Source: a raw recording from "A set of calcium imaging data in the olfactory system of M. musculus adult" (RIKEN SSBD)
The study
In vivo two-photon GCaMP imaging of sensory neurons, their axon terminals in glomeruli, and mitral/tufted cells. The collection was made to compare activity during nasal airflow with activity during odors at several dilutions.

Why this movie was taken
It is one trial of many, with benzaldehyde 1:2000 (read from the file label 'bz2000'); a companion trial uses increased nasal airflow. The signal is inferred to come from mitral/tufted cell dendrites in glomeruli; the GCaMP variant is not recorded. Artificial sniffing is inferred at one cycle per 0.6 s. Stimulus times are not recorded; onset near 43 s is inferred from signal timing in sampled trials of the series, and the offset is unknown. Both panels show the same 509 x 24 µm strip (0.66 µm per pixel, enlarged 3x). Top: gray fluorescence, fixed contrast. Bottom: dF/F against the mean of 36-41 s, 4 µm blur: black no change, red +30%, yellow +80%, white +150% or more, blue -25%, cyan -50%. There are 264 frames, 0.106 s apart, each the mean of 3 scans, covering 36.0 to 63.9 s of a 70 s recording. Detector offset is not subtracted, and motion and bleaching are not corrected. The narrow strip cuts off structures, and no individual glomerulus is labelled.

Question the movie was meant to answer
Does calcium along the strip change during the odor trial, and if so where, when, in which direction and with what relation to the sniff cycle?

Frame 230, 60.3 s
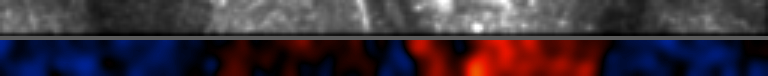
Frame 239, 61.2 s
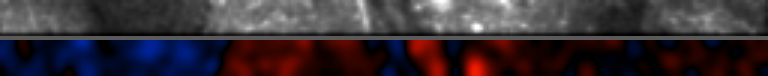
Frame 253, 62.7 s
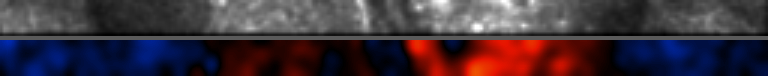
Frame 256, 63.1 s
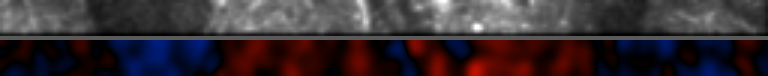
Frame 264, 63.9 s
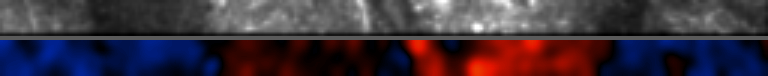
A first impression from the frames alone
After odor, the activity map becomes a near mirror image of the odor map. Frames show: by 60-64 s the low-fluorescence glomerulus, the slanted-dendrite site and, on average, both end tufts lie at or below their means, while the two patches lowered during odor lie above theirs. Bleaching or a field-wide gain change cannot produce both signs. Inference: a negative afterimage lasting at least several seconds, from fatigue of driven inputs plus rebound of suppressed ones. A tilted change in focus is the main alternative, because the bright spots sharpen near 56-57 s.

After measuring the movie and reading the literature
After an odor, the bulb's map partly inverts
In one odor trial from one mouse, tissue that the odor had quieted became more active than before once the odor ended, while most of the tissue it had driven slipped slightly below its starting level.

No blank, odor repeat, flow trace or z-correction is available, so this rests on one odor trial and one airflow trial of one strip.

In the odor trial the inversion is there. Of 16 blocks the odor lowered by more than 3%, 15 end more than 3% above baseline. Of 26 it raised, 19 end more than 3% below, 6 near baseline and 1 above. The maps correlate at -0.73, and at -0.69 to -0.80 with independent baselines. The inverted map is about one fifth of the odor map. 'Near mirror image' is therefore right for sign in most blocks and wrong for size. Timing is also uneven: suppressed patches overshoot within about a second of the inferred offset, while the driven glomerulus falls below baseline only near 60 s. Beads beside the dendrite, and a dark region next to the right tuft, do not invert.

Could processing have made this? Column averaging, light smoothing and dF/F do not create opposite signs in the gray data. Clipping is at most 0.3%, and assumed detector offsets change size but not sign. The frames cover only part of the recording, so recovery is unseen. Focus does change. It recovers while the inversion grows, and patch B has opposite signs at similar structural match. But late changes in patch A and the tufts covary with structure, so a focus contribution there remains possible.

Patch B gives the clearest physiology: its sniff-locked rhythm vanishes early in the odor and returns at about 1.6 times its starting amplitude, at the same phase. Sniff-locked movement does not vanish with it. Patch A shows no such gain, the tufts show no loss in this trial, and the unsuppressed beads also gain.

In the airflow trial no block was lowered by more than 3%, so the two-signed claim cannot be tested there. Undershoot is seen in 18 of 33 raised blocks, while 7 stay above +3%. The end tufts fall 16-20% and lose roughly a quarter to two fifths of their sniff-locked amplitude. A lower flow after the stimulus is not excluded.

Fatigue and rebound are thus compatible explanations, not tested ones. The phenomenon is already published: PMC13066794 reports an inverted odor afterimage in mitral/tufted glomeruli of awake mice. What may be new is the airflow-only after-response and its expression in single sniffs. The likely source paper, Iwata et al. 2017, could not be read.

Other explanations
1. Tilted focus or drift as whole cause (about 10%; contributing to beads and gap2 about 40%). For: structure correlation drops to 0.82-0.92 near 55-57 s and lateral shift reaches about 0.9 displayed px; full z-correction is impossible with one plane. Against: structure recovers while inversion grows. Patch B at r 0.88 (50-52 s) has dF -0.115, at r 0.91 (60-64 s) +0.112. The dim half of pixels still rises (B +0.074, A +0.064). But after 57 s dF does covary with structure in A (-0.57), left tuft (-0.77) and right tuft (-0.54). Shared recovery trends could give this, and a focus contribution there is not excluded.

2. Sniff-locked tissue movement. Lateral movement of about 0.05-0.2 displayed px exists. In patch B it is similar before and during odor (0.10, 0.08) while the calcium rhythm disappears, so it does not create that rhythm. In the airflow trial movement grows with airflow (to 0.2 px) and may add to the signal during the stimulus.

3. Slow spontaneous fluctuation. About 15% for the odor-trial tufts and dim glomerulus, which turn late; under 5% for A and B.

4. Lower nasal flow after the stimulus (about 10%, higher for the airflow trial). Not testable without a flow trace. In the odor trial the tufts' unchanged sniff amplitude speaks against it.

5. Residual odor or slow GCaMP decay. Fits the positive 56-59 s plateau of the dim glomerulus, not its sign change.

6. Bleaching or global gain (<3%).

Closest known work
PMC13066794 (opened, passages plus part of Results; iScience 2026) is the nearest. Two-photon imaging of mitral/tufted glomerular dendrites in awake Thy1-GCaMP6f mice, 4 odors, 7 sessions from 4 mice: ON and OFF vectors anticorrelated (median angle 123.8 deg), called an 'inverted odor afterimage'. Same: tissue, signal, sign reversal outlasting the odor. This covers the present finding. Left as possibly new: resolution of single artificial sniffs, and an after-response to airflow alone. The passages I read contain neither, but I did not read it in full.

PMC5457525, PMC6076288 (abstracts only): separate ON/OFF ensembles and history-dependent contrast enhancement in locust.

PMC4585128 (opened, passages): 30-s odor reduces later glomerular responses for minutes. Same: fatigue of driven glomeruli. Differs: tests later pulses, not the resting map.

PMC8059884 (opened, passages): M/T suppression goes with glutamate falling below baseline. No rebound map in the passages read.

PMC6597857 (opened, passages): artificial inhalation, suppression and clean-air responses; post-odor transients attributed to residual odor.

PMC13116878 (opened, passages): airflow helps set the basal glomerular map; no afterimage in the passages read.

PMC3610170 (opened, passages): apparent offset responses from sniff bursts; not expected if sniffing is artificial, which is itself inferred.

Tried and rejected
- Spatial r as proof: rejected; baseline seconds in the airflow trial reach |r| about 0.8.
- Shared baseline producing the anticorrelation: not so; independent baselines give -0.69 to -0.80.
- One region driving it: r = -0.75 without the dim glomerulus.
- Clipping: at most 0.3% of pixels (patch B) are at maximum.
- Unsubtracted detector offset: assumed offsets of 0, 50 and 80% of the darkest column change sizes, not signs.
- My earlier 1.7-fold patch-B gain and 40% tuft loss in sniff amplitude were relative to baseline F. Against concurrent F they are about 1.6-fold, and about 33-36% (left) and 23-42% (right).
- A general mirror of sniff-locked amplitude in the odor trial: not found; block r with odor dF is -0.44.

